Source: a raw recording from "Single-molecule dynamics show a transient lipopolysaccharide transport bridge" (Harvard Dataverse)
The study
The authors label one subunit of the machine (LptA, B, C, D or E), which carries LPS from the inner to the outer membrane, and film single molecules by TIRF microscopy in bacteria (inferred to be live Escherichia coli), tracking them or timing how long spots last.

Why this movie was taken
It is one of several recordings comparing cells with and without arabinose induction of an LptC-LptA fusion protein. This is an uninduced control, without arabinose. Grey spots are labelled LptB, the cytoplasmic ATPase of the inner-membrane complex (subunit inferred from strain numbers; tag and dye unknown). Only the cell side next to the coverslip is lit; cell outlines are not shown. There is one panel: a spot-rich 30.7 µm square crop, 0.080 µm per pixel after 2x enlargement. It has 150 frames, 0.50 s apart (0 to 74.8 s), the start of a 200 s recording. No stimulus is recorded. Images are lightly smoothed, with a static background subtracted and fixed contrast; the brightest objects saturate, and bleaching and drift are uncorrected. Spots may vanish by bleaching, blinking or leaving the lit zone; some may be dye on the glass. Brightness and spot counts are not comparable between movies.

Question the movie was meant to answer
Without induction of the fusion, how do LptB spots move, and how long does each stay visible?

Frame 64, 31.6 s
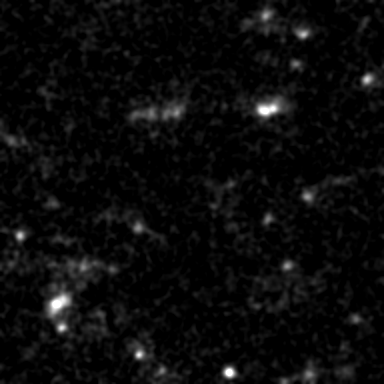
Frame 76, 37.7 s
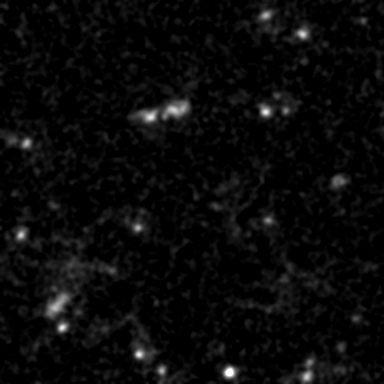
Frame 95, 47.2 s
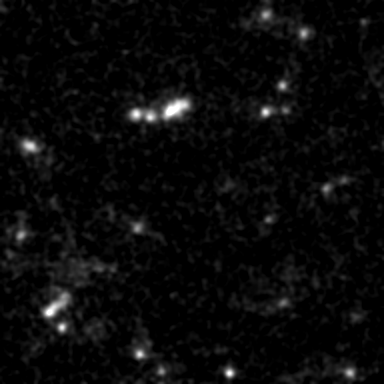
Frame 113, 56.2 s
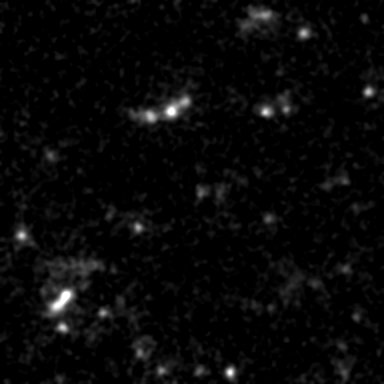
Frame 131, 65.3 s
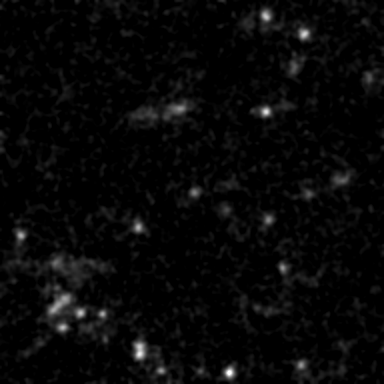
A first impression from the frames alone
A whole band switches from diffuse to focal and back: LptB builds into 3-4 held foci, one site brightens and sharpens, then nearly all loosen within a few seconds. Seen: at 31.6-36.1 s the band is mostly haze. Foci settle from about 37.7 s, four are resolvable or nearly so at 44.7-47.2 s, and by 53.2-55.2 s one is the brightest compact object in the band. By 57.2-59.7 s most are smears again, and the band stays mostly diffuse to the end. It is brighter at 44-56 s than at 31-36 s, against the field-wide fall from bleaching. The notes followed single foci here and did not ask whether capture and release are correlated within the cell. Independent bridging should give unsynchronised gains and losses. Inference: a cell-wide change (bridge partner availability, LPS load or energy state), several complexes accumulating at one patch, or that cell moving closer to the glass. Only one episode is seen, so chance clustering is possible.

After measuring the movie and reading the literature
Apparent cell-wide LptB switch is probably overlapping spots
In one bacterial band, spots of a lipid-transport protein stand still at overlapping times and three fade almost together, but they did not start together, and this one episode cannot tell a shared change in the cell from chance or a slight tilt of the cell.

LptB powers the machine that lifts LPS out of the inner membrane. A labelled LptB that is held stands still as a focus; a free one blurs into haze. The first reader saw one band go from haze to several foci and back and proposed a cell-wide switch. A test over all 400 frames, a cell outline and a count at the brightest, saturated site could not be made.

Seen: in this one band the signal nearly doubles and then halves while the field slowly bleaches, and held foci fill frames 79-113. But 2 of 4 main foci start together; the others start 4-5 s and about 12 s later, and one leaves 9 s early. At the end 3 of 4 lose signal within frames 112-115. Foci were also held before the episode, and weaker ones persist during the 'haze'.

Across six movies, neighbouring foci do not start together more than shuffled ones (18 of 95 within 4 frames, 18.9% against 20.8%). Ends are less clear: 23 of 247 near pairs end within 1 frame (9.3% against 5.8%, p = 0.017) and 49 of 247 within 4 (p = 0.033), but within 2 frames p = 0.14, uncorrected for many settings. The 1-frame test finds planted 10% synchrony in only 58% of runs. So strong coupling is disfavoured and weak shared ending is not excluded. The long C/D pair is the only one of 16 (1.1% in this band by shuffling, 8.8% anywhere), in a band chosen because it looked striking.

A shared ending need not be biology. Haze around a focus falls when the focus ends and rises when one starts, in 148 and 84 pooled events, as slight movement of the cell would give; spread light or selection could too. In this band the left haze is flat at onset and falls at the end, while the right haze dips as D appears, as capture predicts. Two of eight static spots also dimmed near the end.

Could processing do it? The fixed contrast clips the brightest pixels and sets much background to black, which sharpens foci against haze, hides part of the haze and makes D uncountable; smoothing and the 150-frame excerpt remove other episodes. They would not create the focus positions or their separate times. TIRF shows one face only.

Conclusion, inferred: mostly independent foci overlapping, about 55%; local visibility change about 28%; shared biology about 9%. Cause and mechanism are untested. The nearest paper I opened, PMC7089770, shows the same free-and-held behaviour for PBP2; the source paper could not be read.

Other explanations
(a) Local change of visibility, such as the cell tilting or moving axially: about 28%. For: C and D share the frame 76-78 flicker; left-tail haze falls at the end (30.1 to 22.7); halves correlate. Pooled over six movies, haze around a focus falls beyond field bleaching when the focus ends (148 ends: -3.65±0.38 per pixel at 9-14 px, -1.13±0.21 at 14-24 px) and rises when one starts (84 starts: +3.39±0.47 and +0.92±0.25), against mid-dwell controls of +0.81±0.28 and +0.31±0.20. Weak spreading of the focus light or event selection could also do this. Against: left-tail haze is flat at onset (28.3 to 30.4), C and D do not co-fluctuate while held (r = -0.05), B and E keep their own times.
(b) Shared biological change: about 9%. For: the C/D pair, the triple end, right-hand haze dipping as D appears (50.1±3.9 to 38.3±1.5), as capture from a local pool predicts, and the weak excess of shared ends. Against: no excess of shared starts, B and E off time, left haze does not dip at onset or rise at the end.
(c) Several complexes gathering at D: possible as a detail, not countable because of saturation.
(d) Illumination or contrast: about 3%; 6 of 8 static spots are steady at the end, 2 of 8 are not.
Remaining 5%: other or mixed.

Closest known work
Nearest opened: PMC7089770 (passages read), TIRF tracking of PBP2 in E. coli with diffusive, immobile and moving states and track ends mixed from bleaching and unbinding. Same: an envelope protein alternating between diffusing and held. Different: another machine; the passages read do not test neighbours for shared timing.
PMC12498426 (passages): cites the source paper for LPS extending bridge lifetime in vivo; no live-cell synchrony in the passages read.
PMC13742822 (opened, short abstract only): Lpt structure.
PMC8727689 (not opened; abstract): LPS-dependent Lpt complex stability.
Source paper PMC10842706: not available.
Left as new: nothing established; only the untested possibility of shared endings of neighbouring foci. Searches in checks showed no match.

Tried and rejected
First surround test had duplicate events and no bleaching correction; replaced by checks. Static-spot average in a check counted one saturated spot many times; replaced by eight separate spots. My first filing quoted only the 2-frame tolerance for shared ends, which happened to be the non-significant one; all tolerances are now given. It also said haze never dips on capture; the right-hand haze does. The planted test in a check was inflated by chains; replaced. Step counting at D rejected because of saturation. Raw data, 400 frames and cell outlines unavailable.

